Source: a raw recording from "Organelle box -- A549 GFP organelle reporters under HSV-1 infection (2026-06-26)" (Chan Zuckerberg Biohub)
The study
Live A549 human lung adenocarcinoma cells, each well carrying one GFP-tagged organelle marker, are left uninfected or infected with mCherry-tagged herpes simplex virus 1 (HSV-1) at MOI 3. The collection allows organelle markers to be compared with and without infection.

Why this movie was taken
It is one of 9 uninfected control fields (well A5) for G3BP1; 32 infected fields (wells B5, C5) have the same marker. Nobody chose it for what it shows. Four panels show one field: top left, GFP-tagged G3BP1 (a marker for stress granules), maximum projection that may not span the cells' whole depth; top right, label-free phase, one plane; bottom left, the virus's mCherry channel, one plane; bottom right, Hoechst (DNA), one plane. Spinning-disk confocal, 0.352 µm per pixel. There are 7 frames, at 0, 3, 6, 9, 12, 15 and 18 h after virus was added to the infected wells; this well got none. Cells can move, divide or detach unseen between frames. Contrast is fixed, with gamma 0.7; the brightest parts can saturate. Bleaching, drift and focus are not corrected. Fields of one well may overlap.

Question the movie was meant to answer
Without virus, do the distribution and brightness of G3BP1, and the cells and their nuclei, change over 18 h, and if so how?

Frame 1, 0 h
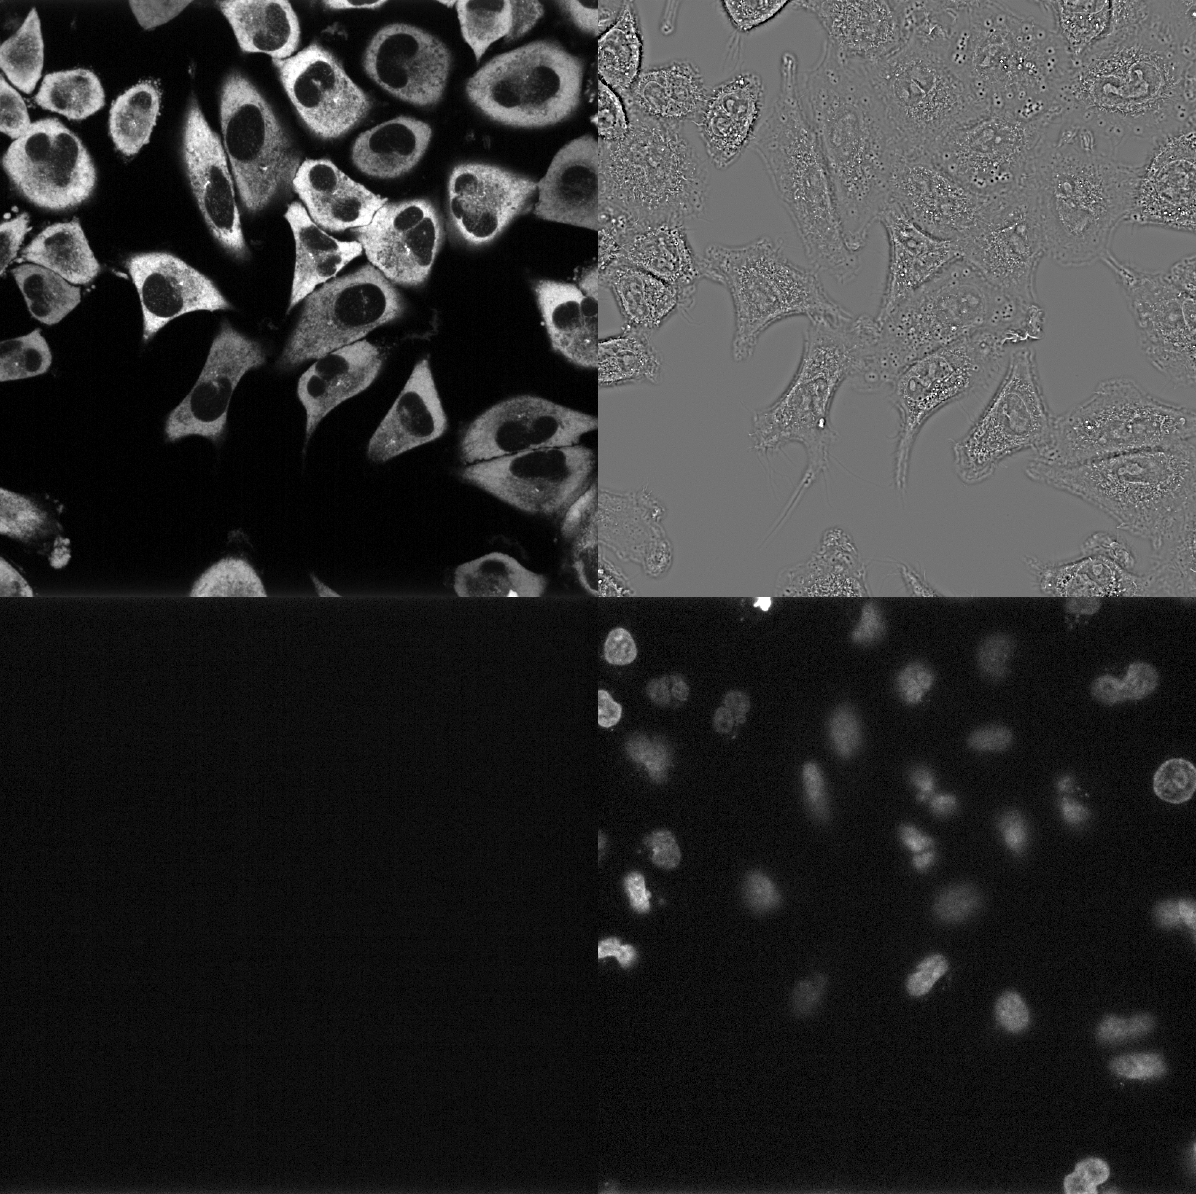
These A549 lung carcinoma cells carry GFP-tagged G3BP1, an RNA-binding protein that normally stays dispersed in the cytoplasm. Work in other cells shows that when stress stalls translation initiation, often through eIF2α phosphorylation, mRNAs released from ribosomes bind G3BP1 and condense with it into stress granules within tens of minutes; these dissolve as translation recovers. In restrictive cells HSV-1 lacking its vhs RNase triggers this response, and vhs normally suppresses it (PMC6821131), so these uninfected cells show what 18 h of culture and imaging does by itself.

At the start the cells look unstressed by this measure: G3BP1 fills the cytoplasm smoothly and is largely excluded from nuclei, with no field of large granules. A few cells hold small bright specks, mostly beside the nucleus, which could be minor condensates or G3BP1 gathered on another structure. Cells differ in G3BP1 brightness, probably through unequal expression and thickness.

Most cells are attached and spread, some drawn into tapered tails, with open substrate for migration or growth. One cell cut by the upper field edge is retracted, its DNA compact and intensely stained, with G3BP1 running over the DNA instead of being excluded; it is probably in mitosis. No mCherry signal is evident, as expected without virus. Many nuclei are lobed, and several cells have two or more nuclear bodies, some with small DNA fragments nearby. This suggests earlier faulty divisions, so abnormal nuclear shape here cannot be attributed to infection.

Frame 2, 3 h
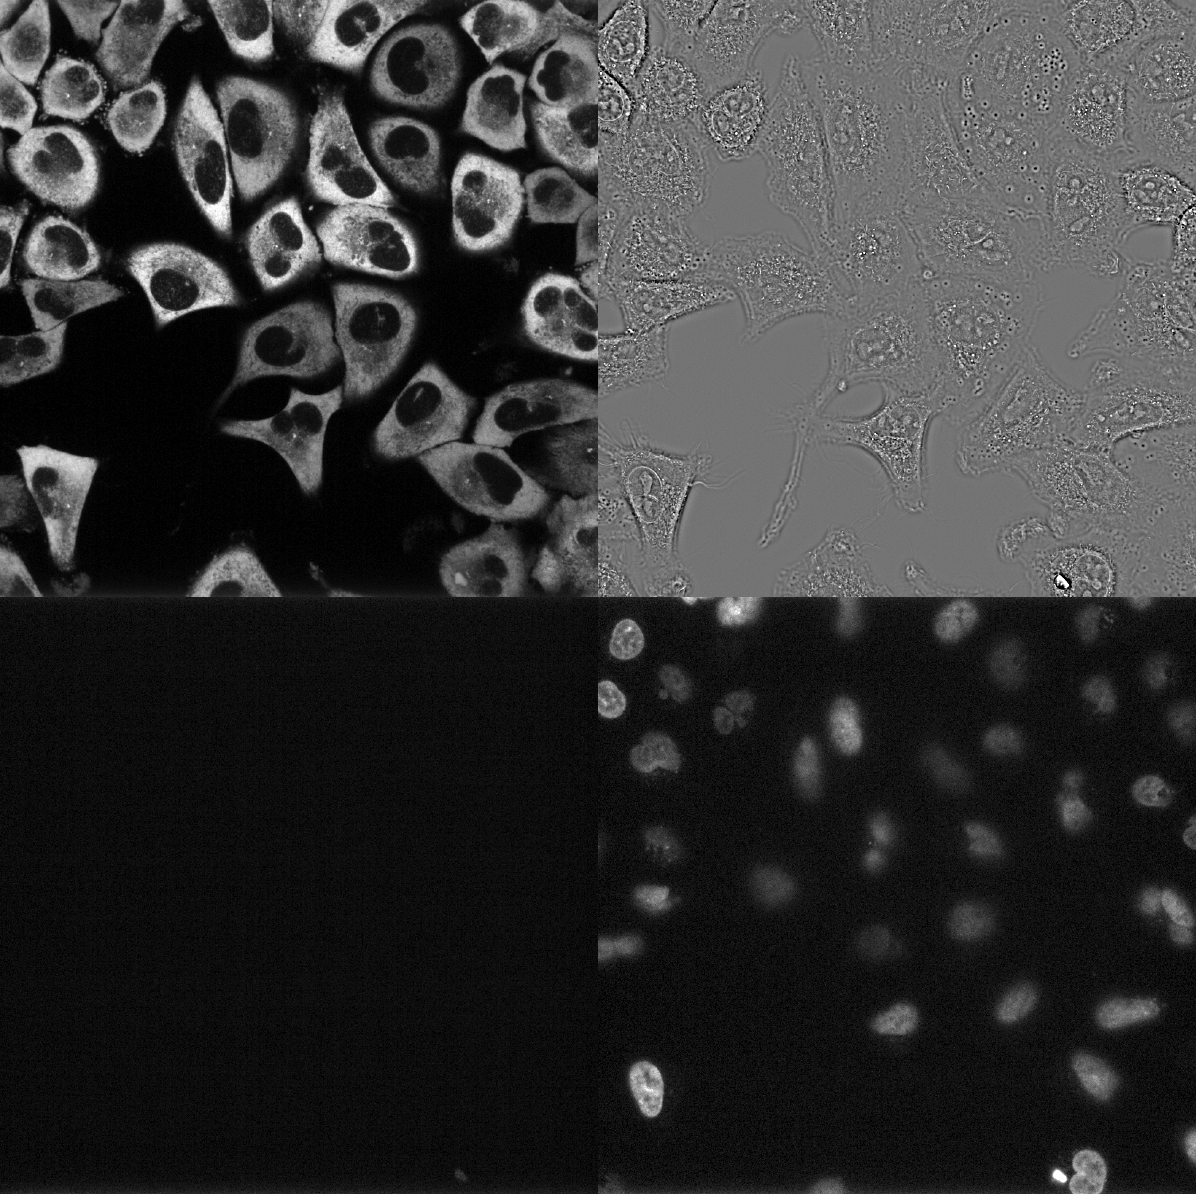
Three hours without virus leave G3BP1 dispersed in the cytoplasm, with no wave of granule assembly, so culture and imaging have not visibly triggered a stress-granule response. Small specks remain beside some nuclei. One recognisable nucleus keeps the same thin G3BP1 line across it, probably cytoplasm in a nuclear-envelope fold rather than a condensate.

The main change is movement. The packed central group loosens and its binucleate cells spread apart. Below them, a cell with a notched nucleus appears to have crawled toward its neighbours, trailing a long tail still attached to the substrate, as expected when the rear releases slowly. A binucleate neighbour has pulled into three points, and another cell now occupies the lower-left gap. At the upper edge, the probable mitotic cell has given way to two flattened neighbours with G3BP1-free nuclei, which may be its daughters, though both are cut by the field edge. No mitotic figure is visible now, so other added cells could be migrants or products of unseen divisions.

Multilobed nuclei persist. The faint mCherry spot coincides with a compact object bright in Hoechst and G3BP1-GFP and refractile in phase, probably dead-cell debris on or in a cell rather than virus.

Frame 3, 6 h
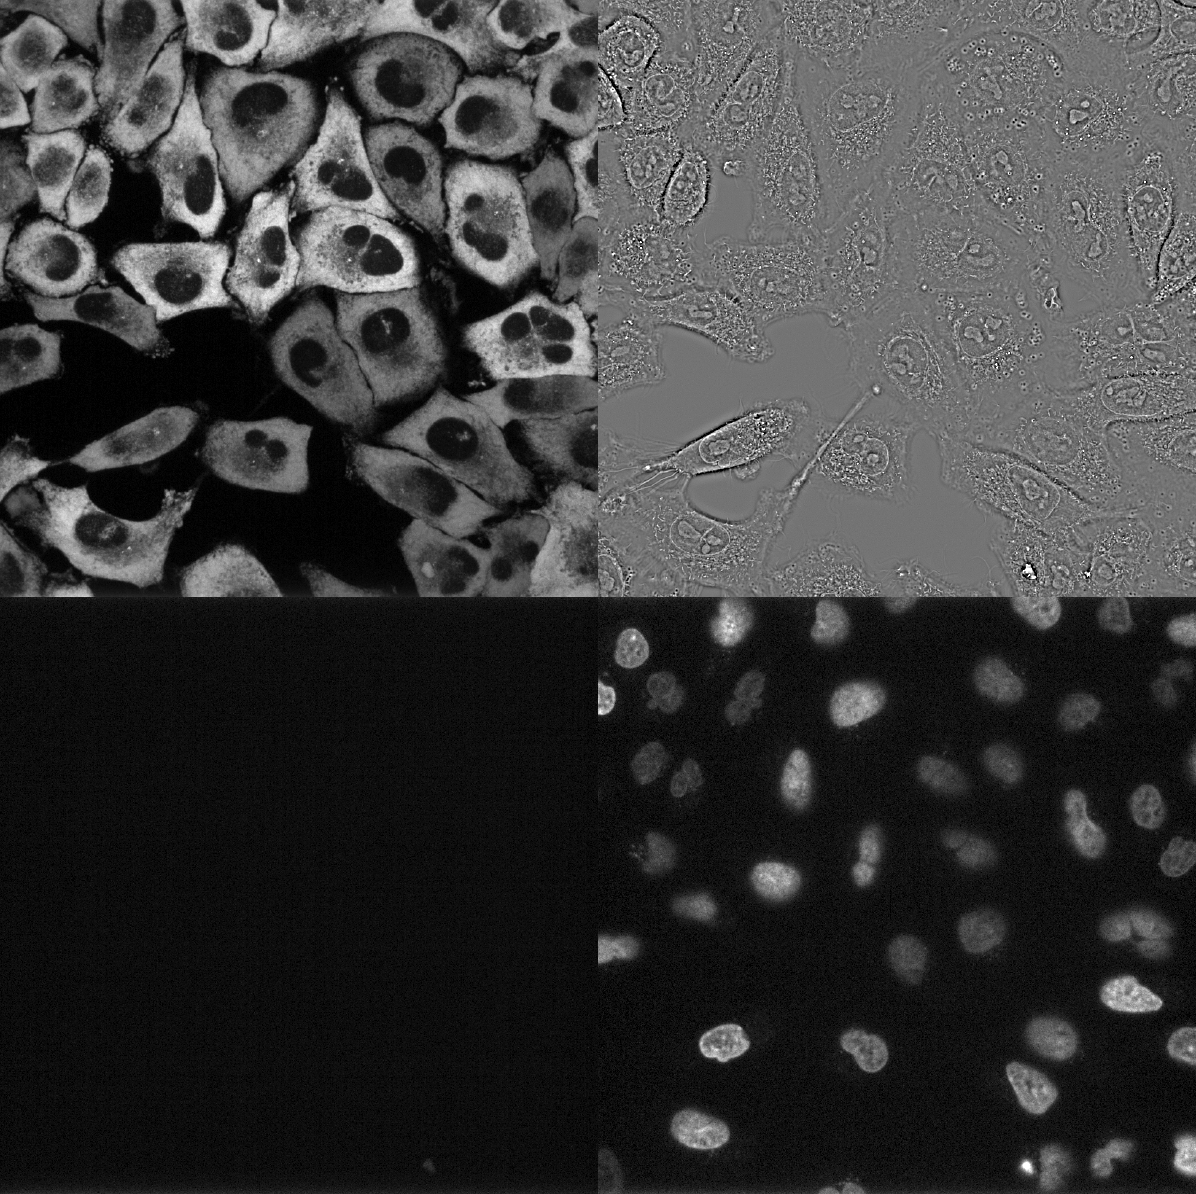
Without virus, these cells keep G3BP1 dispersed at 6 h, so the system still shows no stress-granule wave. The few perinuclear specks persist without multiplying, and the thin G3BP1 line across one recognisable nucleus remains, again fitting an envelope fold.

The cells are instead spreading and closing ranks. Several central cells broaden and now press against one another along long edges. The notched-nucleus cell has lost its broad cytoplasmic tail, leaving a thin strand nearby in phase, probably a tether or retraction remnant. The three-pointed binucleate cell has drawn in its points and moved into open substrate, while the tapered lower-left cell has fanned out, both consistent with migration.

At upper left, two small cells lie side by side where one larger cell sat, possibly daughters of an unseen division. Multilobed nuclei persist; sharper nuclei may reflect focus. The compact debris moved with its host cell, supporting its being on or inside that cell rather than virus.

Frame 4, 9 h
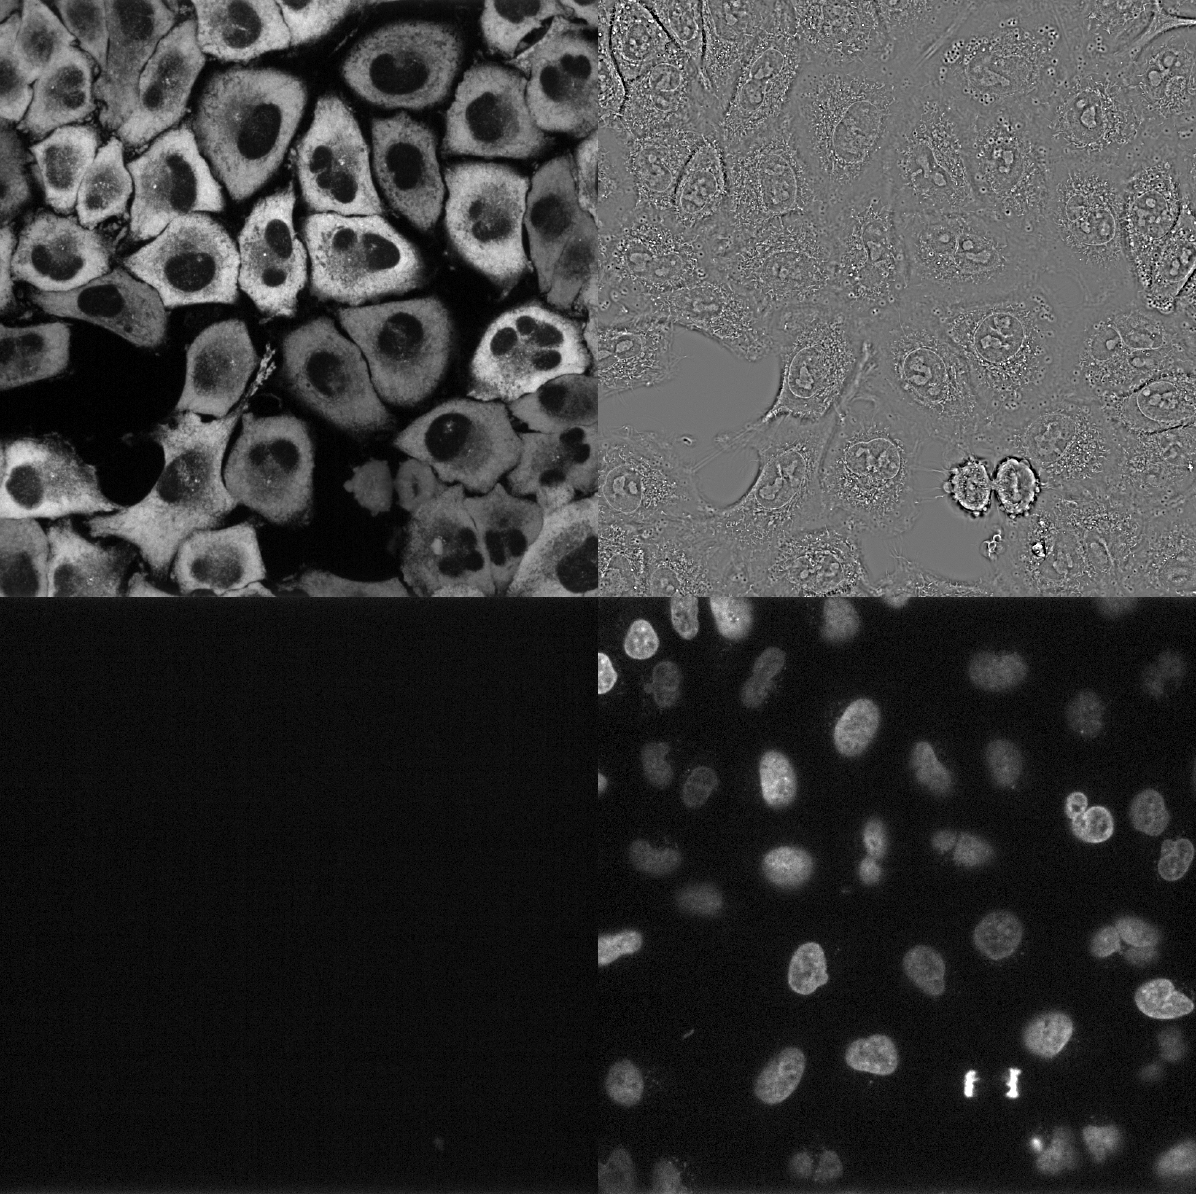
The uninfected population is proliferating: one cell is caught in late anaphase or telophase, the first division seen whole within the field. Hoechst shows two compact, parallel chromosome sets with no visible lagging DNA in this plane, and phase shows two rounded, blebbing halves joined at a narrow furrow, where an actomyosin ring is presumably constricting. The mother is probably the flat, elongated cell that lay here at 6 h; it rounded up unseen. G3BP1 stays diffuse in both halves, so this division is not accompanied by visible granules; their dimness may partly reflect rounded cells rising beyond the projection.

Elsewhere, G3BP1 remains cytoplasmic with only a few perinuclear specks, showing no stress-granule wave. Migration continues: the spindle-shaped cell has apparently moved up toward the central group, and the concave-edged cell has moved in beside the binucleate one. The strand between them now contains G3BP1 and reaches the migrating cells, so it probably holds cytoplasm rather than being only a bare remnant.

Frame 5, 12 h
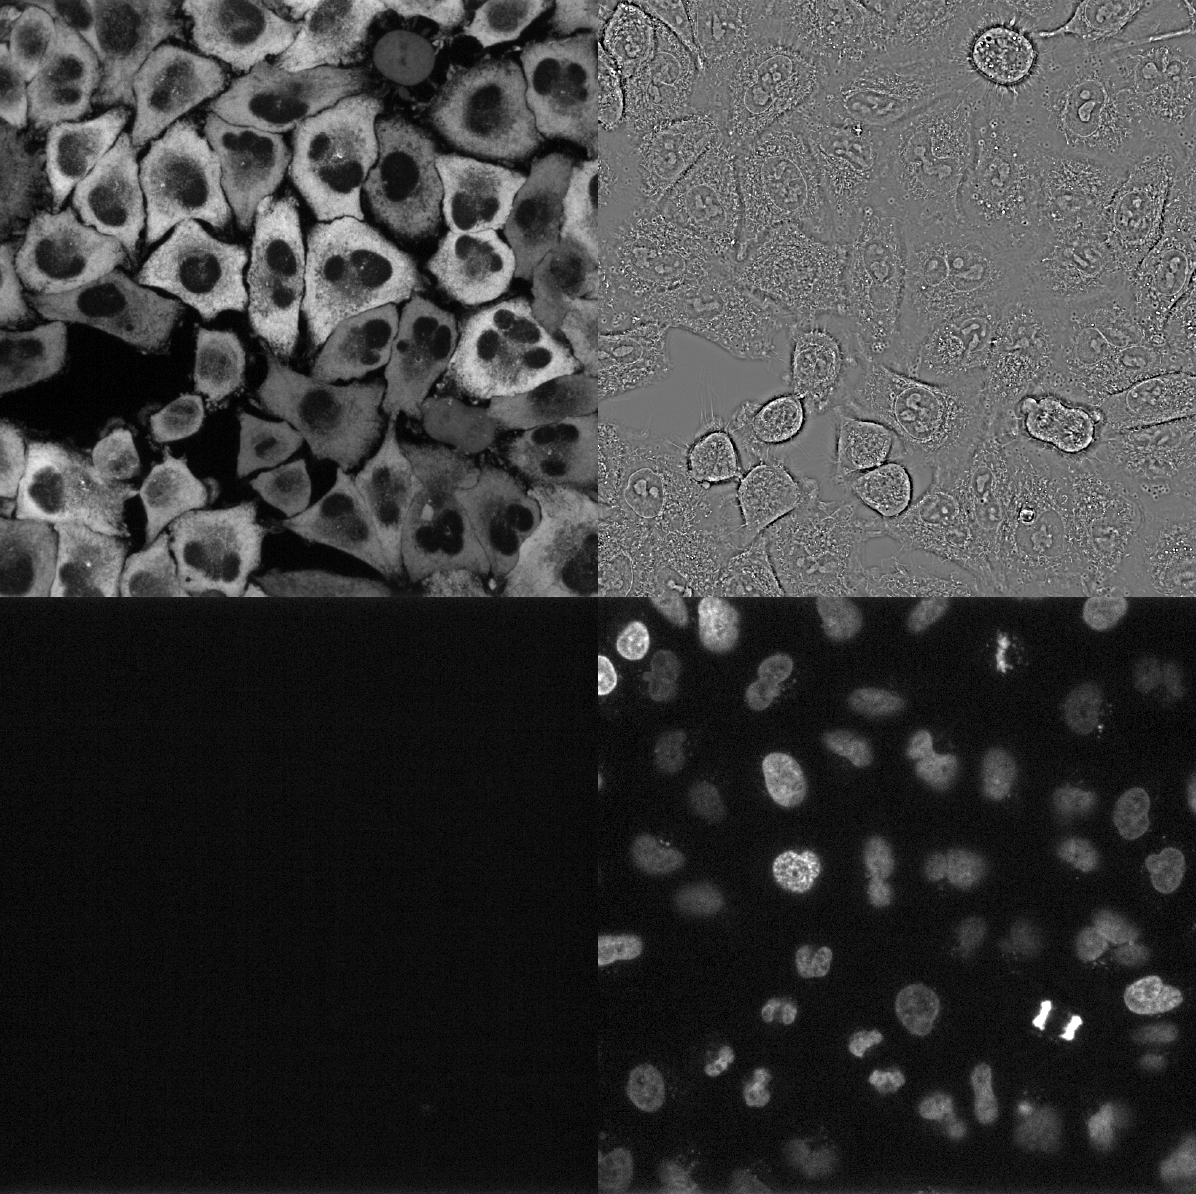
Division now dominates in this uninfected field. The 9 h telophase halves have become two spread, touching cells, so reattachment and nuclear reassembly took under 3 h. Their new nuclei are already lobed despite the clean-looking segregation, so lobing can appear soon after mitosis, perhaps through uneven chromosome decondensation or envelope reassembly.

Beside the gap, the spindle-shaped cell, the concave-edged cell and the binucleate cell next to it have each apparently been replaced by two small, refractile cells with compact nuclei, probably early-G1 daughters of divisions missed between frames. The binucleate cell's double-bodied nucleus, about 270 µm² in section at 9 h, gives way to two of about 110 µm², so multinucleation did not block this division. The notched-nucleus cell has not divided: its single nucleus keeps its size and weak Hoechst signal as the cell spreads down toward the new pair. Several central cells also seem to have become pairs with smaller nuclei. One rounded cell at the top carries a ragged metaphase plate, held to its surroundings by retraction fibres; another is in anaphase, and a central nucleus with clumped chromatin may be entering prophase. Such clustering suggests partial synchrony, though chance is possible.

G3BP1 stays diffuse through metaphase and anaphase and in the daughters. Dimmer signal in rounded cells probably reflects geometry, and only sparse perinuclear specks persist, so division has not brought a visible stress-granule response.

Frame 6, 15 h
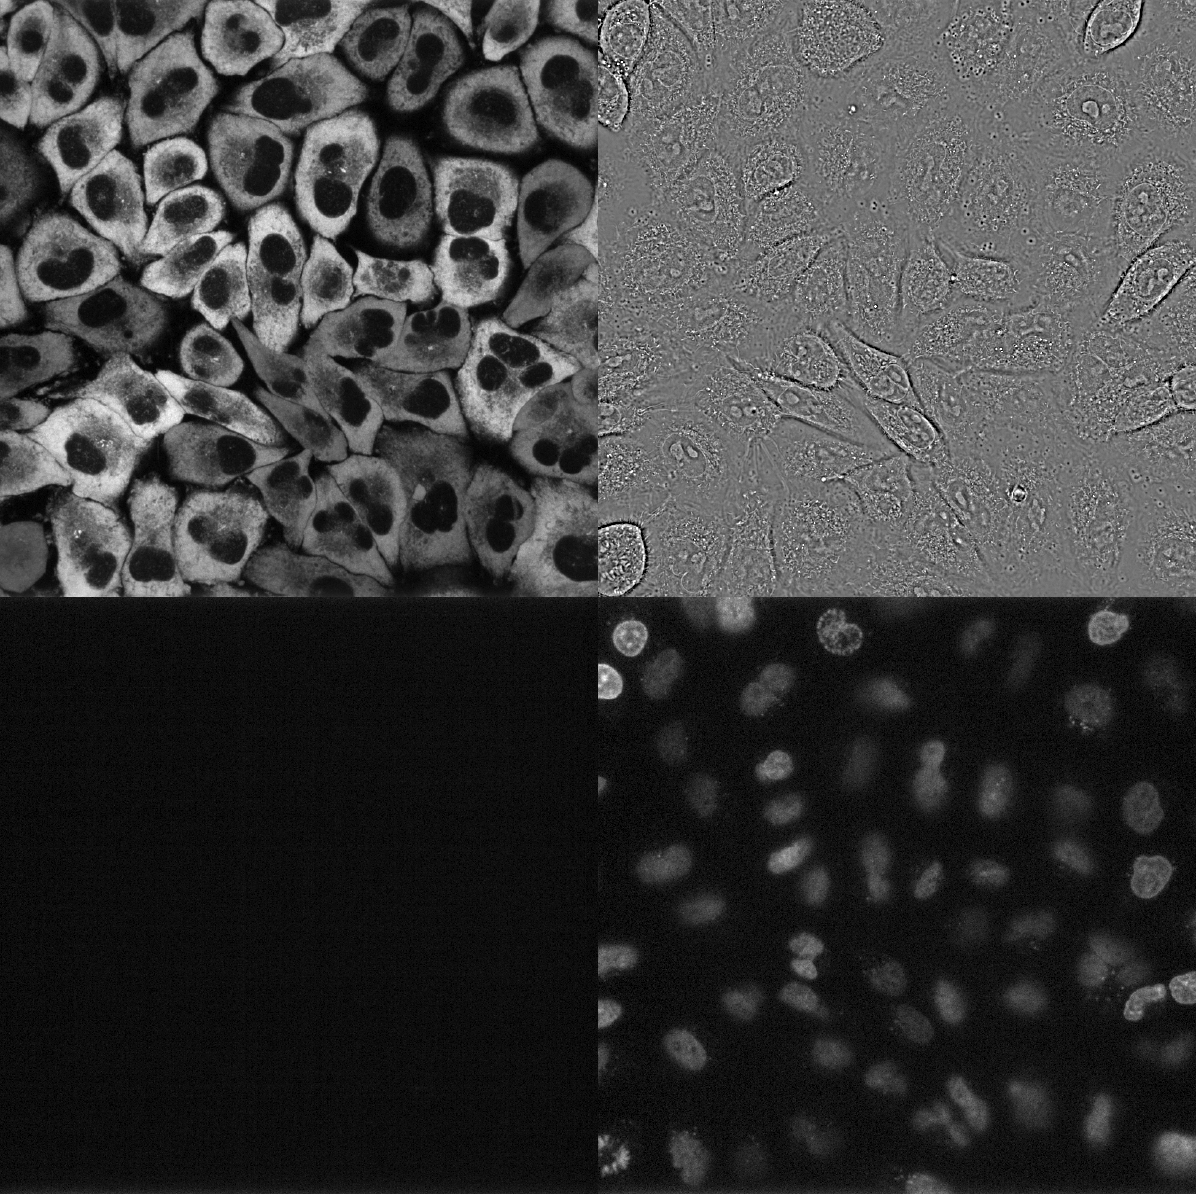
The uninfected cells keep dividing and their daughters are filling the field. The rounded metaphase cell has become two spread neighbours, and the central cell suspected of entering prophase is now apparently a pair with smaller nuclei, supporting that reading. The large-nucleus cell above it also seems to have divided. The small refractile daughters have spread or elongated, and together with migrating neighbours they have closed most of the gap.

The large central binucleate cell has apparently split into two small cells still meeting at a refractile dot in phase, probably a midbody, so this second multinucleate cell also completed division. In one daughter, G3BP1 outlines many small compartments where the nucleus should be, yet the single Hoechst plane shows one oval DNA mass. The compartments could therefore be deep cytoplasm-filled folds in a nucleus still reassembling; chromosomes scattered by an abnormal mitosis and enclosed separately remain possible above or below that plane.

Two more cells are in mitosis. One at the top has clumped chromatin but still excludes G3BP1 from its nucleus, so its envelope is probably intact (prophase); a rounded corner cell has condensed chromosomes and G3BP1 throughout, consistent with envelope breakdown. G3BP1 otherwise stays diffuse, with only sparse perinuclear specks.

